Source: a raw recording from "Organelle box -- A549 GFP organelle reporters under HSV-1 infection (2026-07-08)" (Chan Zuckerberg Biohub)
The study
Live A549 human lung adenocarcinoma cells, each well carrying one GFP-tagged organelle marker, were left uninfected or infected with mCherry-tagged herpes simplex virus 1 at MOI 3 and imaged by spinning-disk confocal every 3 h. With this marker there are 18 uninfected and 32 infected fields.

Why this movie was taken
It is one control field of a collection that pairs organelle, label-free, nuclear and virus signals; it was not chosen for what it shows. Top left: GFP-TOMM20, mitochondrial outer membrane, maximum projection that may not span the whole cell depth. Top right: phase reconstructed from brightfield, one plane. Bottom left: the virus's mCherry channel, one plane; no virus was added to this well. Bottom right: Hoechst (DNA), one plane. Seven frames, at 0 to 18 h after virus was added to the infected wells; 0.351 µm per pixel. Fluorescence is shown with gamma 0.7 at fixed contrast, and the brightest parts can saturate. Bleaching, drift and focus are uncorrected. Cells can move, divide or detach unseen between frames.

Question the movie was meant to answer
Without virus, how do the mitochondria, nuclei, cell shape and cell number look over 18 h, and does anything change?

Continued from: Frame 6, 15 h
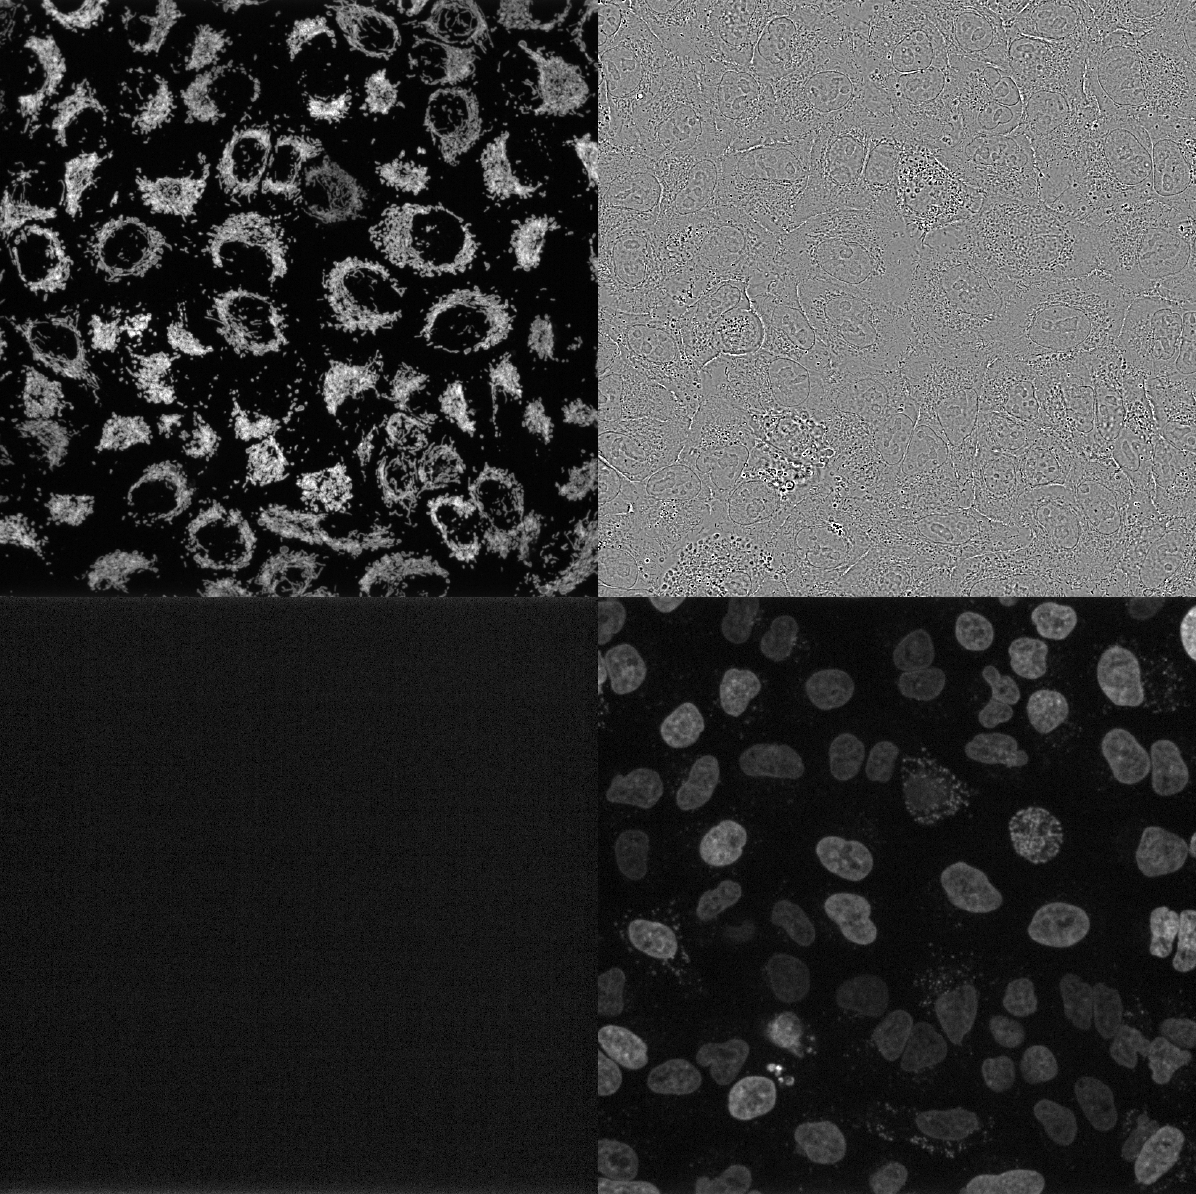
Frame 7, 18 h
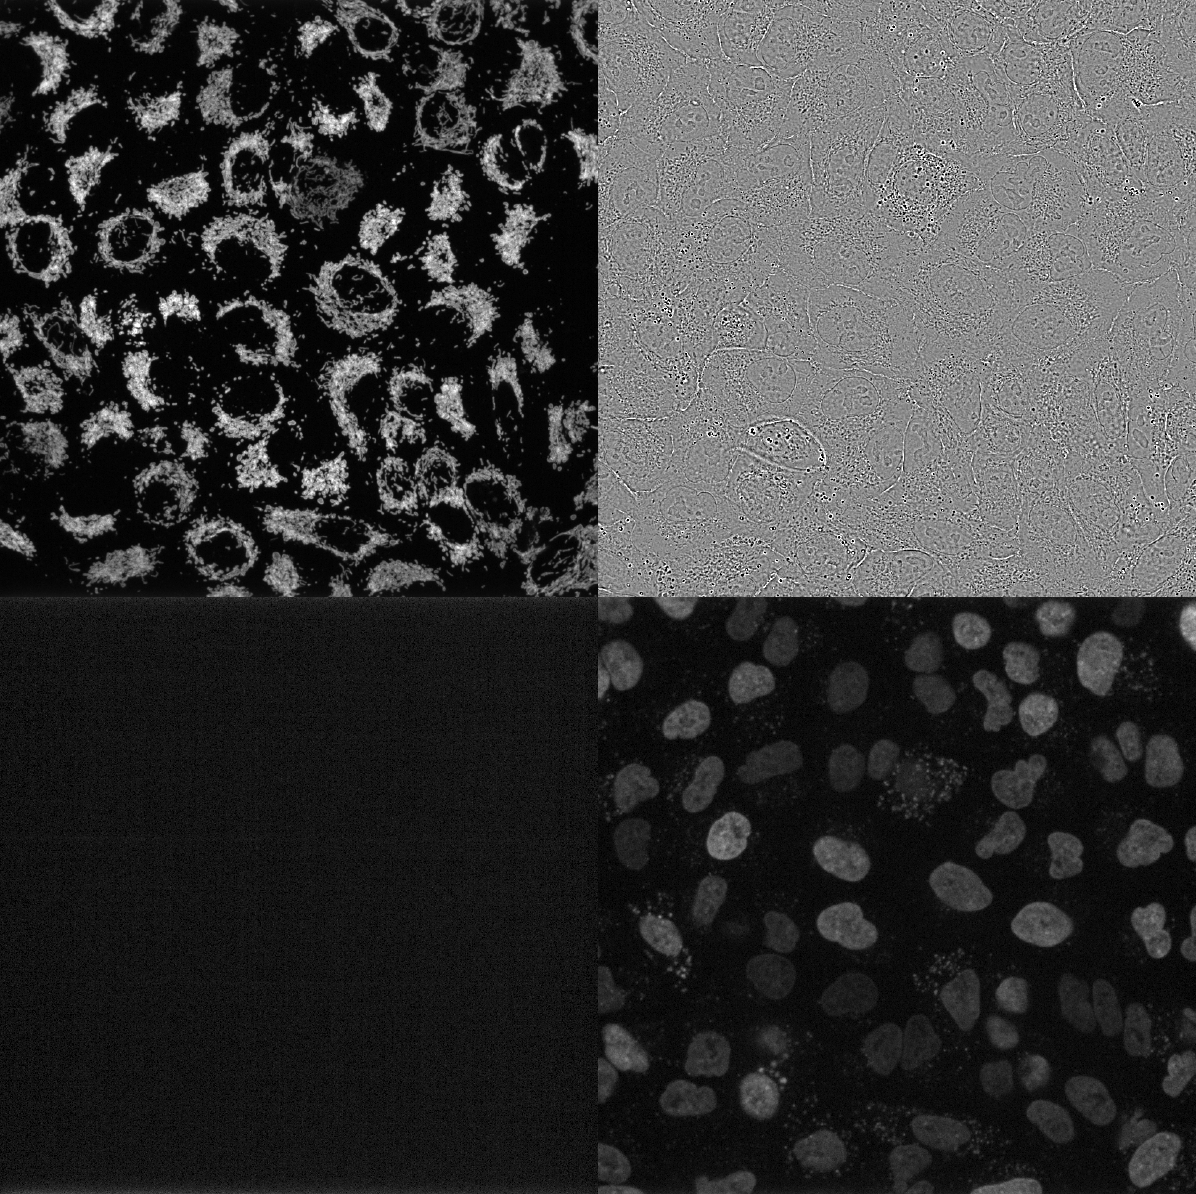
The prophase cell has evidently completed mitosis: its spotty nucleus and TOMM20 ring have given way to two interphase nuclei, each with its own compact mitochondrial cluster. Another large nucleus in the upper right has probably divided too, as two small nuclei now lie in its place. No mitotic chromosomes are visible now, but one frame cannot show that crowding has slowed proliferation.

The faulty-mitosis cell has lost its coarse blebs and become a smooth-edged oval that holds a dim, speckled nucleus and some TOMM20 signal. The compact DNA fragments lie outside this outline, against the neighbour's nucleus and among the neighbour's mitochondria, so they were probably shed and perhaps engulfed. My apoptosis reading is therefore less secure; the cell may be dying slowly, recovering or being squeezed upward by neighbours. The swollen-mitochondria cell stays compact, its rings now more scattered.

Several interphase cells carry cytoplasmic Hoechst specks, possibly dye held in lysosomes, so such specks do not mark infection. Over 18 h without virus, the sheet filled in, nuclei became more numerous, and mitochondria stayed diverse, fragmenting in mitosis and in a few sick cells. mCherry stayed empty.

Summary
A549 cells spread by crawling into free substrate and by dividing, while TOMM20-labelled mitochondria surround or cap their nuclei and are passed on at division. At 0 h about a quarter of the field was bare. Facing margins met by 9 h (about 5% bare), only small openings remained at 12 h (about 1%), and the layer looked continuous from 15 h. Visible nuclei rose from roughly 44 to 79 by approximate count, which includes edge cells and any that crawled in.

Mitotic figures at 3, 9, 12 and 15 h were followed by probable daughter pairs, and many other pairs appeared between frames, with the largest rise in nuclei from 9 to 12 h. At 9 and 12 h, metaphase-like cells held short, dispersed mitochondria, probably through mitotic fission, although one at 3 h still held many curved threads; prophase-like cells at 12 and 15 h kept their mitochondria around the nucleus. Daughters soon showed compact or filamentous networks of their own. A few cells were abnormal throughout: one apparently failed mitosis, one kept swollen, ring-like mitochondria, and another remained granular though it re-spread. Blebbing or rounding was often reversible.

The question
Without virus, mitochondria stayed diverse, as rods, filaments, perinuclear rings and caps, with no sheet-wide collapse; clear fragmentation or swelling was mainly in mitotic and a few sick cells. Interphase nuclei remained oval to lobed and became more numerous. Cells went from spread islands with free edges (0 h) to a crowded layer (15 and 18 h). Hoechst signal dimmed in many nuclei, here and in another uninfected well, plausibly from bleaching, dye loss or dilution by division, so dimming alone cannot be a viral effect. mCherry stayed empty.

The movie answers this partly. Frames 0, 9 and 15 h show growth and closure clearly, and a field of another uninfected well also closed its gaps by about 12 h, but one field at 3 h intervals cannot give division or death rates, and single-plane Hoechst limits nuclear comparisons.

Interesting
1. The failed-mitosis cell had branched chromatin at 0 h and a smooth outline around a dim nucleus at 18 h. Compact DNA fragments appeared about 14 µm from its nucleus at 15 h and lay outside it, against a neighbour's nucleus, at 18 h. It could be dying slowly while the neighbour engulfs its debris, or surviving after shedding fragments. I am moderately sure mitosis failed, unsure of its fate or whether the fragments came from it. Test with H2B imaging every 5 min, a caspase-3 reporter, a membrane marker and z-stacks.

2. One cell kept swollen, ring-like mitochondria for 18 h, blebbing and partly re-spreading on the way. It may survive with damaged mitochondria, or be held in place by neighbours after losing function. The persistence is fairly clear, viability is not. Test with TMRM, a membrane-integrity dye and cytochrome c staining.

3. Some cells carry cytoplasmic Hoechst specks, including the granular cell with dim TOMM20, which carried them from 0 h and was not seen to divide. Dye in lysosomes, engulfed debris or cytoplasmic DNA are all possible; I favour lysosomes with low confidence. Test with LysoTracker, anti-DNA staining with DNase, and a Hoechst-free control; p21 staining would ask whether the granular cell is arrested.

